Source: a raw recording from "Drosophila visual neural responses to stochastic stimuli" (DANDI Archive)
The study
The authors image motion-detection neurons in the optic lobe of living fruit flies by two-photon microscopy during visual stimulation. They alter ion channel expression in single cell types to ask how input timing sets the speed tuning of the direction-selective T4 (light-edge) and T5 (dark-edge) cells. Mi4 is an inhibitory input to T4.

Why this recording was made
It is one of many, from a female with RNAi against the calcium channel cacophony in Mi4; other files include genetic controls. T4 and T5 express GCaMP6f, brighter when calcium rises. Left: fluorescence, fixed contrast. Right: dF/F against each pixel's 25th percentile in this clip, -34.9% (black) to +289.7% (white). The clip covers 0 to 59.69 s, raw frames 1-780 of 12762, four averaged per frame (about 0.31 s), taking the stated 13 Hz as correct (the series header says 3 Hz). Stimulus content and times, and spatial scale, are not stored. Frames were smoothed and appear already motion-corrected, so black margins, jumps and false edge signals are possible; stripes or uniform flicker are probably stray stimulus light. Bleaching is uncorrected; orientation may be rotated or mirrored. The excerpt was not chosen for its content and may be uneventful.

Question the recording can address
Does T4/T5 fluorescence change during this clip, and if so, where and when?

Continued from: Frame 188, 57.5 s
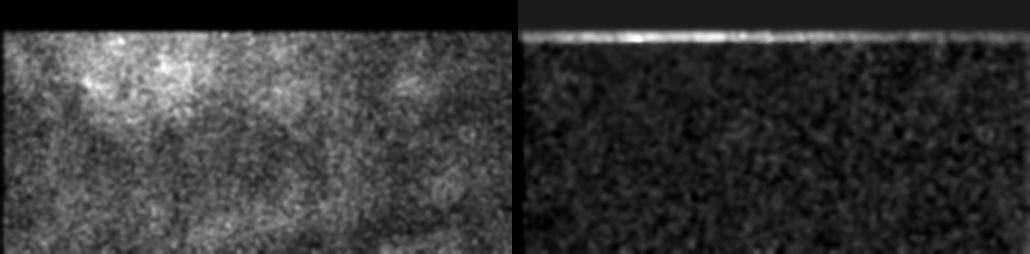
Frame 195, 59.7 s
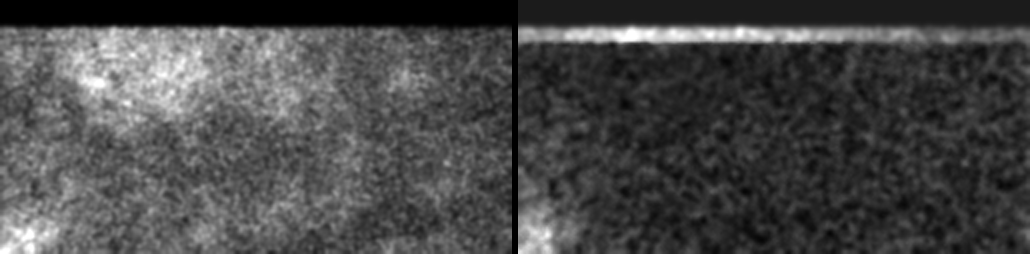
A local group of T4 and/or T5 processes is becoming active just as the clip ends, and it repeats an earlier response. Calcium stays near baseline through 59.1 s; a weak rise appears along the side border at 59.4 s, and by 59.7 s a compact cluster brightens strongly in the corner that responded at 11.1 s. As then, the stray stimulus light begins to climb across the whole field about 2.5 s beforehand. The same corner responding at the same delay after the same change of light makes a stimulus-driven response much likelier than chance movement. A light edge re-entering this part of the visual map would excite T4 through depolarisation and voltage-gated calcium entry, although T5 cannot be excluded.

The side margin closes by 58.5 s without any response, and the edge strip thickens at 59.7 s with a shift much smaller than the cluster, so displacement explains the signal poorly. The densely labelled patch again shows no dF/F rise of its own; it brightens only with the stray light.

T4/T5 fluorescence therefore changes in brief, local episodes that follow stimulus changes, but this last one's decay is unseen, and Mi4's effect needs stimulus details and controls.

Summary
T4 and T5 compare inputs from neighbouring visual points to detect moving light and dark edges; calcium entering active cells brightens GCaMP6f. Here brief local rises travel across the neuropil, separated by quiet. Activity starts in one corner at 11.1 s and reaches the far side by 14.8 s; a weaker wave follows the same way from 23.1 to 26.8 s. The order then reverses: weak rises on the far side at 32.3-32.6 s precede stronger ones at the first corner at 35.4-37.5 s, and the strongest wave runs from the far side at 44.6 s to the first corner's side border at 48.3 s. The corner responds again at 59.7 s. Each wave accompanies a change in field-wide light: rising at about 9-13, 33-38 and from 57 s, falling at about 21-27 and 46-50 s. That light is equal over dim and bright tissue and shared by other flies, so it is stray stimulus light, not calcium. Moving light and dark edges are the likeliest drive. The densely labelled patch never clearly responded, and the strip along the cut edge reports the image margin.

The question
Yes. T4/T5 fluorescence changes locally, all away from the densely labelled patch: 11.1-14.8 s from corner to far side, 23.1-26.8 s weakly the same way, 32.3-37.5 s in reverse (not followed continuously), 44.6-48.9 s strongly in reverse, and 59.7 s in the corner. A faint rise in the first second is uncertain. Between waves, on held light or dark, no local response exceeds the noise. Waves cross most of the view in about 4-5 s, far beyond any image shift. Slow brightening of the whole field should not be counted as a response. The movie cannot separate T4 from T5, identify layers, or show what Mi4 knockdown does.

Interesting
1. Activity crosses the neuropil in both directions, twice each, with light rising then falling. This could be light and dark edges sweeping the retinotopic map one way and then back, driving T4 and T5 in turn (T4 prefers light and T5 dark edges, PMC7069908). Moderate to high confidence in moving edges, lower in cell type. Test with the stimulus log and separate T4 and T5 drivers.

2. Sites differ in preference. The far cluster responds about five times more strongly in the 44.6 s wave than in the other three, while the corner responds most when light rises. This could reflect direction- and contrast-selective subtypes in different proportions. Moderate confidence, from single passages. Test over the full recording with repeated edges in both directions, and compare with controls for an effect of Mi4.

3. The densely labelled patch stayed without a response beyond the stray light. It could serve another visual region or preferred direction, or have a high resting signal that masks small rises. Its silence is fairly secure; the cause is a guess. Test with edges in several directions and with stray light subtracted.

